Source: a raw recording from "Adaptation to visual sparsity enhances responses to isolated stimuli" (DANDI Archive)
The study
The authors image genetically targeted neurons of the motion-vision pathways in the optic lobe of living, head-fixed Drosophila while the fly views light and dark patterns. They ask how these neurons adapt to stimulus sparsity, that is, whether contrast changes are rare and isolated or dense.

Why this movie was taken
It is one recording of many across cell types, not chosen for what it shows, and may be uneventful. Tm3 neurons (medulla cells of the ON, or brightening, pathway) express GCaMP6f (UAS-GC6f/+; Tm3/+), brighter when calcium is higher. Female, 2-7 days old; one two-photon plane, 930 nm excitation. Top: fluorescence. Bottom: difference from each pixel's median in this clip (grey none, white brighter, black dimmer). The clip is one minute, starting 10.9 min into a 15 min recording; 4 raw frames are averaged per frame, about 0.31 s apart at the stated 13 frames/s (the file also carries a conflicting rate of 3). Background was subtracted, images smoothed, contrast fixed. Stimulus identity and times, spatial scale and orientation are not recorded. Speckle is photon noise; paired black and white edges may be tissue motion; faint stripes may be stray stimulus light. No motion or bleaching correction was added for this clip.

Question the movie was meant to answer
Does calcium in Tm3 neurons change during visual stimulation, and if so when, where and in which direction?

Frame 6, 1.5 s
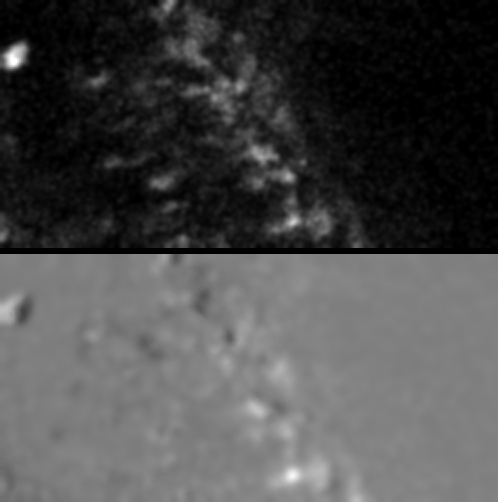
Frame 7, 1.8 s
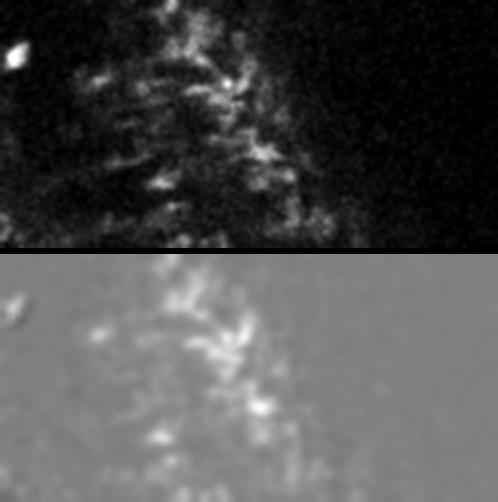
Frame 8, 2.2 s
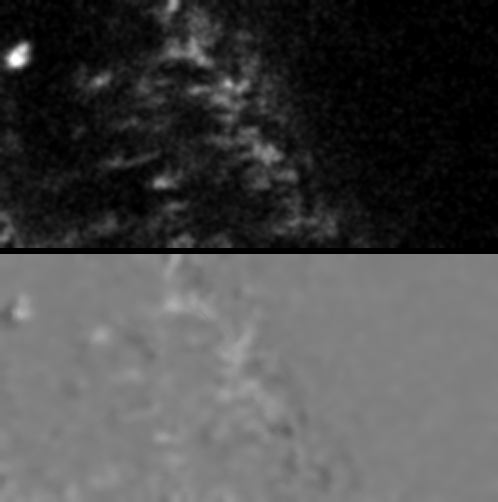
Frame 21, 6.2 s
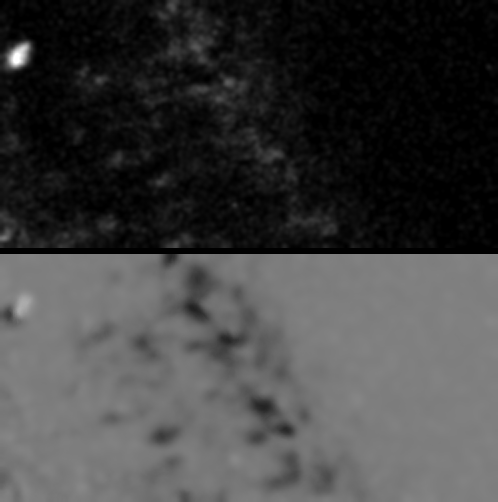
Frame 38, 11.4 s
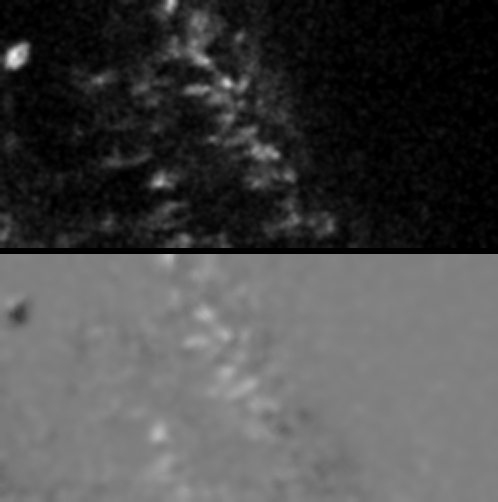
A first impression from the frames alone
Lower columns lead upper columns in almost every resolved response, by about one averaged frame. Seen: the lower end rises first at 1.5, 5.2, 10.8, 14.2, 18.2, 24.3, 35.1 and 40.9 s, and usually falls first. Inference: either the pattern repeatedly crosses these columns in one direction, or response latency is graded across the retinotopic array. The second would be surprising because T4 compares timing between neighbouring columns. Line-scan skew within a raw frame is at most a quarter of an averaged frame, so it could contribute but not easily make the whole delay.

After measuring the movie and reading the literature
A steady response delay across fly Tm3 cells
In this one fly, Tm3 cells at the lower right of the picture usually respond about a fifth of a second before those at the upper left; a moving pattern is the likeliest reason, but this recording alone cannot tell that from a fixed delay in the tissue.

Neighbouring columns of the fly medulla look at neighbouring points in space, so an order of activation along the array means either that the stimulus moved or that latency differs in the tissue. The first reader saw the lower end of the Tm3 band lead the upper end.

First, what failed. Stimulus times are missing, so flashes cannot be compared with opposite motion. Within this minute the delay does not change: one fixed delay map fits 7 of 7 non-overlapping windows, and I withdraw an earlier argument that it varied. This movie therefore cannot by itself separate constant-velocity motion from fixed latency.

The delay itself is seen. Over 0-41 s the upper band follows the lower by 0.56 averaged frame (0.17 s), equally for rises and falls, well above a shuffled null; six segments are ordered over about 0.22-0.25 s. Of the eight listed events, five show a clear half-rise lead, one almost none and two slight reversals, so 'almost every response' is too strong. The map runs mainly right to left, not simply bottom to top. Averaging and scan skew could add at most a quarter frame; motion and saturation are small.

The cause is inferred from other flies. In L3, four of four isolated responses cross the array monotonically, two from each end, over 0.24-0.82 s (visible). In Mi1 the slope changes sign and varies more than a fixed delay would (p about 0.01). Moving stimuli were thus very probably shown in this dataset, and those two arrays have no fixed order. The other two Tm3 movies do not share the gradient, one being almost uninformative. I put a drifting pattern at about 60%.

Against it stand the constant slope, the absence of reversal here, and iso-delay lines that do not follow the presumed columns. A lag between layers inside Tm3 (about 20%) would explain the last, and pairs chosen as same-column lag by 0.18-0.46 frame in most cases; but the column axis was judged by eye and residual correlation, fall times do not order with depth, and Mi1 lacks a steady equivalent. A fixed retinotopic latency gradient remains at about 15%.

The nearest paper opened, PMC13211874, aligns receptive fields before averaging; the cited Tm3-Mi1 difference is about 15 ms. The source paper could not be read. A retinotopic sweep would be ordinary, so interest is low; the claim covers one fly and one minute.

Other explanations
(1) Layer-dependent latency or kinetics along each Tm3 cell, mixed into the apparent lower-versus-upper lag: about 20%. For: slope along an assumed 20-degree column axis is -0.27 to -0.41 in 7 of 7 windows; eight pairs (same-column by eye or control) lag 0.10-0.46 frame at 0-41 s. Against: column axis judged by eye and by residual correlation, so a plain sweep could look the same; fall areas are not ordered with depth; Mi1 has no steady equivalent; one same-column pair gave -0.02 at r 0.41 after 44 s.
(2) Fixed latency gradient across the retinotopic array: about 15%. For: constant map in 7 of 7 windows. Against: 0 of 2 other Tm3 movies share it; absent as a fixed order in L3 and Mi1, but those are other cell types and flies.
(3) Line-scan skew: about 2% as main cause; at most a quarter frame against 0.7-0.8.
(4) Motion, saturation, noise: about 2%.
(5) Different amplitude or decay at the two ends: about 1%; rise and fall lags match.

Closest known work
Nearest: PMC13211874 (opened, passages): Mi1 and C2/C3 calcium receptive fields from flickering ternary bars, and edges moving in eight directions. Same: columnar medulla calcium under spatial and moving stimuli. Differs: cell types; receptive fields aligned before averaging; no array-wide delay map in the passages read. Left as new: only the delay map of this Tm3 recording.
PMC8371135 (opened, passages): Tm9, Tm4, T5 receptive fields, centres aligned. Same: position-dependent columnar responses. Differs: OFF pathway, no delay gradient in passages read.
PMC5435463 (opened, passages): T4 connectome, cites about 15 ms Tm3-Mi1 timing difference. Same: Tm3 timing. Differs: between cell types and over ten times shorter.
PMC10522332 (opened, passages): two-photon imaging at 6-13 Hz, 930 nm, drifting gratings. Same: similar imaging. Differs: T4/T5 and lobula plate cells, ROI averages.
PMC10115446 (not opened): T3 in bar tracking; not Tm3 timing.

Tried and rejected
An earlier argument of mine is withdrawn: that the slope across columns changes and vanishes after 44 s. With non-overlapping windows and a null that keeps the residual's spatial and spectral structure, its variation is what one fixed delay gives (p about 0.55), and the x slope persists at 44-52 s. Bootstrap errors in checks treat neighbouring blocks as independent and are too small. Also tried: plain cross-correlation, replaced by spectral lag validated on a synthetic shift; pure lower-to-upper gradient, rejected by the two-dimensional fit; decay differences with depth, none ordered; windows after about 52 s, not usable.

